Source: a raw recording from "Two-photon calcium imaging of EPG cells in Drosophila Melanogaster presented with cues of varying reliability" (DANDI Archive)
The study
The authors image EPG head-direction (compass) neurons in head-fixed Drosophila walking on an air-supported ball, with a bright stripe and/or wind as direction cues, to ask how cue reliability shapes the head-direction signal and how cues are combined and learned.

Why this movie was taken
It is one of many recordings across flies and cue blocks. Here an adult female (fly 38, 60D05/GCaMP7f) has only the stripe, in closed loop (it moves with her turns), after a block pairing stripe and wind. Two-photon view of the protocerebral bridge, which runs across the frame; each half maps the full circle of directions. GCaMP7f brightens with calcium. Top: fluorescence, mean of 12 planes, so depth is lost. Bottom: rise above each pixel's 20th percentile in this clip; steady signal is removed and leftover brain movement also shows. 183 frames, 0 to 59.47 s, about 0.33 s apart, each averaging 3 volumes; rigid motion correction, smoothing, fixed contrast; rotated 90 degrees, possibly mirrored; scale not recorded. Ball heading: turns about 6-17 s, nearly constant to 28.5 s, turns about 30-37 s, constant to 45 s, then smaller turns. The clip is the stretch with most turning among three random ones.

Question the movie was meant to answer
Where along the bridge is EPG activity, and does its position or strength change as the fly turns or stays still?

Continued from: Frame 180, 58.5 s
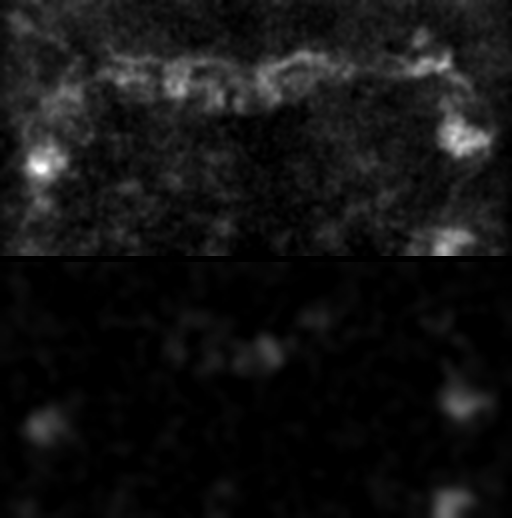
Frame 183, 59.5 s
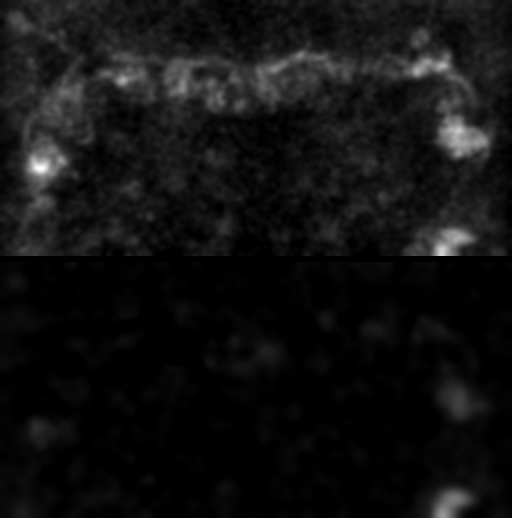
The EPG bump keeps losing strength as the clip ends, and no direction is clearly favoured. The first half's outer tip rises slightly at 58.8 s but drops sharply by 59.1 s, and its partner, the second half's innermost glomerulus, fades to a faint, diffuse patch around the midline. The second outer tip declines more slowly and is the strongest rise left in the bridge at 59.5 s, without a clear rise in the first half's inner glomeruli to match it. A further drift to the far side is therefore not supported. Persistent brightness outside the bridge means movement may also inflate the surviving tip.

As in the earlier pauses, gain probably falls with turn-related PEN drive or arousal. Across this clip, EPG activity was strongest around turning, mostly shifted back and forth across the map's seam, and faded during stillness. Without stripe position here, the movie cannot show how accurately the stripe anchored it.

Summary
EPG neurons encode heading as one activity bump, copied into each half of the bridge. In other work, PEN neurons push it during turns [PMC5440168] and ring neurons tie it to landmarks.

The bump began weakly at one half's inner-to-middle glomeruli (0.0 s) and strengthened there by 6.5 s. From 10.1 s it was divided across the map's seam, gathered on the far side at 13.1-13.7 s, returned by 16-17 s, then faded below detection by 25.5 s. It reappeared near the same place at 30.1 s, sharpened on its original site at 32.7 s, straddled the seam from 33.3 s and slid to the far side as it faded (37-46 s). It revived there at 46.4 s, swung to its original side by 47.1 s, moved onto the seam at 48.7 s, and returned to its original side by 51 s. It then slid back toward the seam and faded by 59.5 s.

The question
EPG activity occupies matching zones: mostly the original inner-to-middle glomeruli with the opposite outer arm or tip (0.0, 32.7, 47.1, 53.3 s), or the reverse pair across the seam (13.4, 41.5 s). Position changes with turning, in both copies together. Of 12 sampled 1.5 s steps with over 8° of turning and a measurable bump, 10 show the bump shifting in the sense the turn predicts and two show almost no shift. Size matches less well: the bump sometimes moves more than the sampled turn (46-47 s) or lags it (33-36 s), and the same heading, about -47°, falls some 75° apart on the map at 34.5 and 54 s. Strength is high around turning and falls during stillness (17-28, 37-46 s). Place is roughly kept through both pauses. Heading is sampled only every 1.5 s, the 20th-percentile baseline hides steady activity, and brain movement affects some frames (35.6-35.9 s). Without stripe position, stripe anchoring and cue reliability remain untested.

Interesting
1. A weak bump probably survives stillness. Raw fluorescence at the original leader is about 45% above its lowest level in the first pause (25-29 s) but within about 5% of it in the second (42-46 s), when the far-side tip and inner glomeruli are raised by 55-90% instead. Opposite changes at two sites argue against bleaching. EPG neurons may hold direction at low activity, or the unmoved stripe may maintain it. Confidence is moderate to high for persistence, low for its cause. Test: darken or shift the stripe during pauses.

2. The bump is tied less tightly to heading here than in a wind-only clip from the same fly, where position and heading correlate at about 0.95 in strength, against about 0.4 here. The map's offset from the ball may drift or jump, and two places sometimes trade strength in opposite phase (11.8-13.1, 31.4-32.3 s), as competing bumps under shared inhibition would; unsampled rapid turns could contribute. Confidence is moderate to low, with one clip each. Test: align faster imaging with ball velocity and stripe position, then weaken inhibition by silencing candidate Delta7 neurons.

3. A structure outside the bridge, cut by the frame edge, is among its brightest at 59.5 s while the bridge is dim. Its signal rises and falls partly with the second half's outer tip, in this clip and in the wind clip (correlation about 0.6-0.7 in both). It could be another 60D05-labelled neurite with its own calcium activity, or tissue moving into the imaged volume. Confidence is low. Test: image a wider field with a calcium-independent red marker.

